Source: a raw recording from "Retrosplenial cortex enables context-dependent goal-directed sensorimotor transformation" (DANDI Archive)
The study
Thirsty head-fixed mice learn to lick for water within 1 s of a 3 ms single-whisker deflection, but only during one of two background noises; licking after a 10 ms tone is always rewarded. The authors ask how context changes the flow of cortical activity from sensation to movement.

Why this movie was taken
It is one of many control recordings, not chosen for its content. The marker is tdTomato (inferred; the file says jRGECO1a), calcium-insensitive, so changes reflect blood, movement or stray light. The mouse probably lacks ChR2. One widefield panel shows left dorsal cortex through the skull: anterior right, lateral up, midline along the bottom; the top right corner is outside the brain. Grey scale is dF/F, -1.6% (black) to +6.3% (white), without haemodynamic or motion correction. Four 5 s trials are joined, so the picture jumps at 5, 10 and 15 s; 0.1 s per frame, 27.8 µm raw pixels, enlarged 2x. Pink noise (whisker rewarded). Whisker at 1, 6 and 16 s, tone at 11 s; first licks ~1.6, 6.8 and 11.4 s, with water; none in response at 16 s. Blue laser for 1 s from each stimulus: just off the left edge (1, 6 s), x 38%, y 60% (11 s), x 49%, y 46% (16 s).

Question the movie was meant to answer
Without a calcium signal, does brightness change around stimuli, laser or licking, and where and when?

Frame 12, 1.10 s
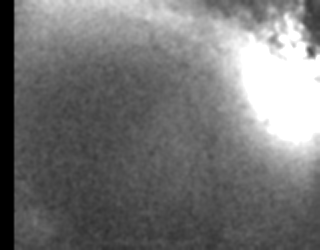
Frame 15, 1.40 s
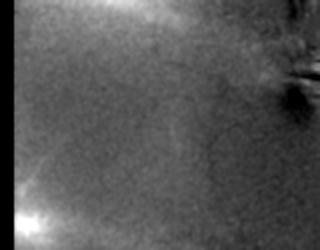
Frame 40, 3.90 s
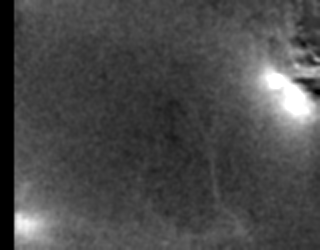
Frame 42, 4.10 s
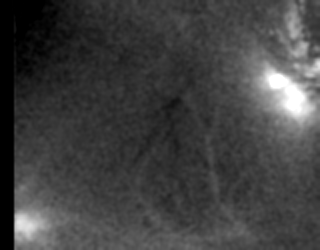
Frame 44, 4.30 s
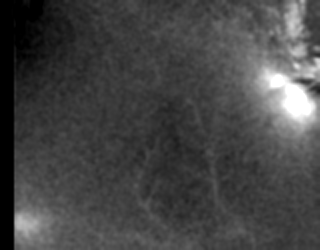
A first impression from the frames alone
Posteromedial brightening has a fixed, vein-like shape in all lick trials, whatever the laser position. Seen: in each lick trial the same compact patch, oblique line and midline streak brighten within about 0.4 s of the cue (1.4, 6.4-7.3, 11.3-11.9 s). The patch flickers, outlasts the laser by seconds (3.9, 9.6, 14.7 s), and appears equally when the laser targets central cortex. It stays bright while the anterolateral edge recovers (4.5, 14.2-14.7 s), so a simple opposing tilt does not explain it. Established: blood absorbs excitation and emission, so a vessel that empties or moves aside brightens, and body movement can displace the brain within the skull. Inference: the shape resembles the sagittal sinus and veins joining it. Lick-linked bracing, posture or neck movement may shift brain against sinus or redistribute venous blood, producing a fast positive signal easily mistaken for activity in retrosplenial or medial visual areas.

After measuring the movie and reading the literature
Midline patch and veins brighten around cued responses
In a mouse whose red protein cannot report nerve activity, a patch and thin lines near the brain's midline brightened in all three trials in which it licked, starting before the first recorded lick, and the oblique line matches one of its veins, so the signal is probably blood, movement or light and not nerve activity.

The protein in this mouse does not report calcium (genotype inferred), so brightness should reflect blood, movement or stray light. What could not be tested comes first: there is no raw baseline image, haemoglobin channel or body record, so cause and mechanism are inferences.

Seen: a posteromedial patch, an oblique line and a midline streak brighten in 3 of 3 lick trials and in 0 of 1 no-lick trial. The patch gains at least 4.6, 5.1 and 7.4%, against -0.9%, starting 0.1-0.4 s after the cue and before the first recorded lick. Including two other movies, 5 of 5 control lick trials in two mice show a patch rise.

The oblique line lies on a vein. Against a vein map from the same mouse without laser, the lick trials score 0.53, 0.63 and 0.67; 26 no-lick windows reach at most 0.33. But this holds in 3 of 4 lick trials of this mouse: the fourth scores 0.27 at the cue, inside the null, and matches only later (0.49). The patch is not identified as a vessel (0.38).

The laser is not the cause: the shape appears with no laser, is absent in a no-lick trial with the laser just off that edge, and outlasts the laser. Nor is the signal strictly tied to licking, since it also occurs without licks. Of nine sudden anterolateral darkenings, a rough sign of movement, six came with a patch rise.

Mechanism is open. Symmetric bright ridges disfavour veins sliding sideways. A uniform added glow, magnified over dark veins by dF/F, could explain the oblique line at the cue, because its contrast follows its surround (r=0.84). It cannot explain the anterior vein, which brightens late in trial 1 while its surround darkens (+0.63, -1.62); yet that vein did not brighten at the trial 1 cue. A depth shift remains possible. I give venous blood loss 45%, displacement or focus 30%, added light 20%. The first reader's argument from the anterolateral edge recovering holds in the picture, but the edge is clipped at white.

The source passages read do not describe this; a control figure may plot part of it. Its main window of 120 ms largely precedes the signal. The nearest known result is early haemoglobin loss in midline veins at running onset (PMC11931294), and a whisker-lick study with tdTomato mentions positive midline signals (PMC8285666). What is left is a well-resolved case in one mouse, useful as a caution for late retrosplenial signals.

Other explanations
1. Brain displacement, tilt or focus change: about 30% as main cause. For: patch and anterolateral edge move oppositely in the same frames and 6 of 9 edge drops carry a patch rise. Against: symmetric ridges, but a depth change would also be symmetric and is untested.
2. Added light (scatter, ambient or skull glow), magnified by dF/F where F0 is low, i.e. over dark veins and edges: about 20%. For: oblique ridge proportional to surround (r=0.84). Against: anterior vein behaviour (r=-0.04). Without F0 it cannot be excluded for the patch and oblique line at the cue.
3. Blue laser (stray light or laser-evoked vessel change): under 3%. Same shape with no laser; +0.21% (about nothing) with the laser just off the left edge in a no-lick trial; outlasts the laser by seconds.
4. Neural activity: under 3%, but the tdTomato genotype is inferred.
5. Lick contact itself: unlikely to start it, as it precedes recorded licks by 0.3-1.0 s in 4 trials. Jaw opening averages 103 ms after the whisker cue, so jaw movement remains possible.

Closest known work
Nearest: PMC11931294 (opened in part): in awake mice, running onset gives an early haemoglobin drop in veins from the sagittal sinus and in meningeal veins. Same: fast loss of absorption in midline veins with movement. Differs: running not a cued lick; haemoglobin measured directly, whereas here it is inferred.
PMC8285666 (passages opened): tdTomato controls in a whisker-to-lick task showed 'some positive intrinsic optical signals' in midline and frontal regions. Same marker, kind of task and sign; vein shape not described in the passages read.
PMC12119086 (passages opened): GFP rises about 1% in V1 at locomotion onset, sometimes in blood-vessel-shaped patterns.
PMC4181491 and PMC8802326 (openings only): dural vessel constriction in locomotion; fidgets drive haemodynamic signals.
Left as new: only the resolved vein match and pre-lick timing, in 3 trials of one mouse.

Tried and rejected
Laser as cause: rejected (no-laser movie; no-lick laser trial). Strict lick-locking: rejected (precedes licks, also occurs without). Sideways slip alone: disfavoured by symmetric ridges. Uniform added light alone: rejected for the anterior vein, NOT for the oblique line. Patch as a mapped vessel: inconclusive (0.38). Vein match at the cue in rec_16214342: failed (0.27, inside null). First patch ROI included the black border; redone.
Could processing make it? Five-frame averaging blurs onset to 0.1 s; joining trials makes steps at 5, 10, 15 s, not at cues; the per-pixel 25th percentile cancels in my within-trial differences; clipping understates the patch and flattens its shape; division by a low F0 could magnify lines over veins, which remains open. Excerpting limits counts: 4 trials per movie.

